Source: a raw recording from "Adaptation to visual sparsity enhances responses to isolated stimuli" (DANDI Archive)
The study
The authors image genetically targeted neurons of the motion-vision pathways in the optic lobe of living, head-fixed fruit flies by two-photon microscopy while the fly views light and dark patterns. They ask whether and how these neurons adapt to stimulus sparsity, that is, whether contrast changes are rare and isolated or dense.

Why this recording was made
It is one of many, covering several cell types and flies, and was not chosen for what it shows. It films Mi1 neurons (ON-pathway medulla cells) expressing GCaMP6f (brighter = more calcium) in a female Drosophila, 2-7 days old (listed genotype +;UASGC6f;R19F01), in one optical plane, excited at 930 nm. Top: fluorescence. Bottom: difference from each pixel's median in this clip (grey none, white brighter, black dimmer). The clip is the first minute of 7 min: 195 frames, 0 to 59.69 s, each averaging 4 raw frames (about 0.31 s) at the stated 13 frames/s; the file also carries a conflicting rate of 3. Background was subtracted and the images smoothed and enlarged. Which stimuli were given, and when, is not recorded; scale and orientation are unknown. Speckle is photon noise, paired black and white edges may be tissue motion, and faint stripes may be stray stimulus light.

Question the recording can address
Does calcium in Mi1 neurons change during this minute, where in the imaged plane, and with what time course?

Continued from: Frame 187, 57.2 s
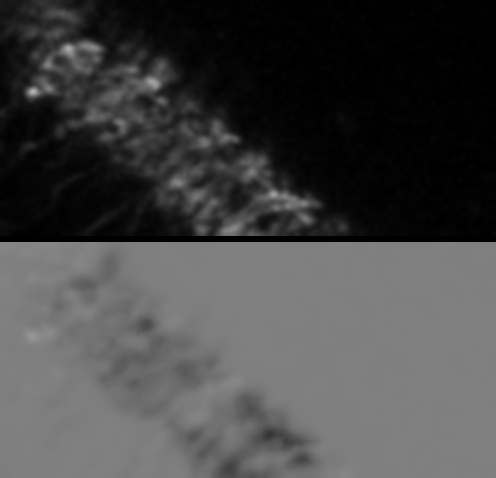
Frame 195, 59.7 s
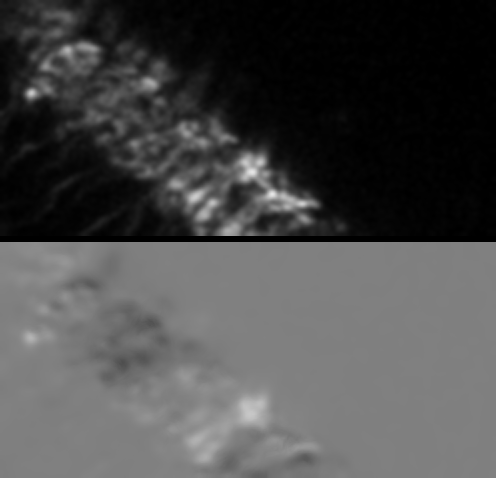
Mi1 cells at the strongly responding end break the shared low within a second, and their calcium stays high far longer than after the sweep, suggesting sustained or repeated light drive there. Between 57.5 and 58.2 s a block of arbors just inside the tip surges across the band's thickness, while the outermost tip and mid-band stay below median. Its core remains strong through 59.4 s and is fading by 59.7 s. Meanwhile its tip side fades first and arbors toward mid-band rise, so activity shifts inward over about a second. Arbors around the compact group rise modestly, then sink as the strip beside them deepens below median.

A slow light edge, or local increments with staggered ends, could relieve L1 inhibition in this pattern. GCaMP6f decay alone would not hold the core up this long. Paired edges at the tip suggest slight movement, so its residual differences are weak evidence. Strong responses persist to the end of this minute without obvious run-down, but without stimulus timing that neither shows nor excludes adaptation.

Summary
Mi1 neurons carry local brightness increments from each visual column toward T4 motion detectors. In other work, darkness makes L1 inhibit Mi1 through glutamate and light relieves that inhibition, although other synapses share the task (PMC6845231). GCaMP6f reports the resulting calcium.

Here Mi1 arbors were repeatedly active. Broad surges came at 0.3 and 4.3 s, then nine times from 7.4 s at intervals averaging 6.1 s: 7.4, 13.2, 20.0, 25.5, 31.7, 37.5, 44.0, 49.8 and 56.0 s. These nine crossed the band in alternating order, from the compact group's side toward the tip at 7.4, 20.0, 31.7, 44.0 and 56.0 s, and from the tip inward at the others. Between surges, blocks of neighbouring arbors varied separately, such as the tip near 51.7 s and the longer response near it from 58 s. Calcium also stayed about 1.6 times its median from 9 to 13 s, and was low along the band near 28 s.

Mi1 cells in another fly of this dataset surged within about 0.6 s of each of these times and also in alternating order. The broad responses are therefore locked to the stimulus programme, most probably light edges sweeping alternately in two directions. The stimulus itself is not recorded.

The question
Yes: Mi1 calcium changed throughout the imaged band, in broad travelling surges and in restricted blocks (12.6, 48.0, 54.2 and 59.4 s). Surges rose within one or two 0.3 s frames, crossed the band in about 0.5 to 1 s, and decayed with time constants of about 0.3 to 0.9 s; some blocks stayed high for about 2 s or more. The conflicting frame rate could lengthen all these durations, though decays this quick suit the stated 13 frames/s. Opposite changes in neighbouring arbors with stable outlines favour calcium over focus; movement was largest in the first 3 s and smaller near 25 s. Peak signal showed no clear trend across the nine sweeps, so there was no obvious run-down, but without stimulus identity this cannot test adaptation to sparsity.

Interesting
1. Broad responses alternated in direction about every 6 s, in two flies. I am sure of the rhythm and fairly sure of the order; edges moving back and forth are the likeliest cause, and staggered flashes remain possible. Faster imaging with receptive-field mapping and edges of known direction would test it.

2. Active blocks had sharp borders and often spanned the band's thickness (12.6, 48.0 and 54.2 s). They may be groups of columns, perhaps sharpened by lateral inhibition. Their existence is clear; their column identity is probable, and inhibition is a guess. Single-column flashes with and without surrounds, then silencing of candidate inhibitory neurons, would separate stimulus borders from circuit sharpening.

3. Sweeps collapsed quickly, yet calcium stayed high from 9 to 13 s and near the tip from about 58 to 59.4 s. Sustained light, repeated increments, locally slow clearance or, for the plateau, the fly's state could explain this. I am moderately sure the durations differ. Identical brief and long flashes at each column, with voltage imaging, would distinguish prolonged drive from slow calcium.

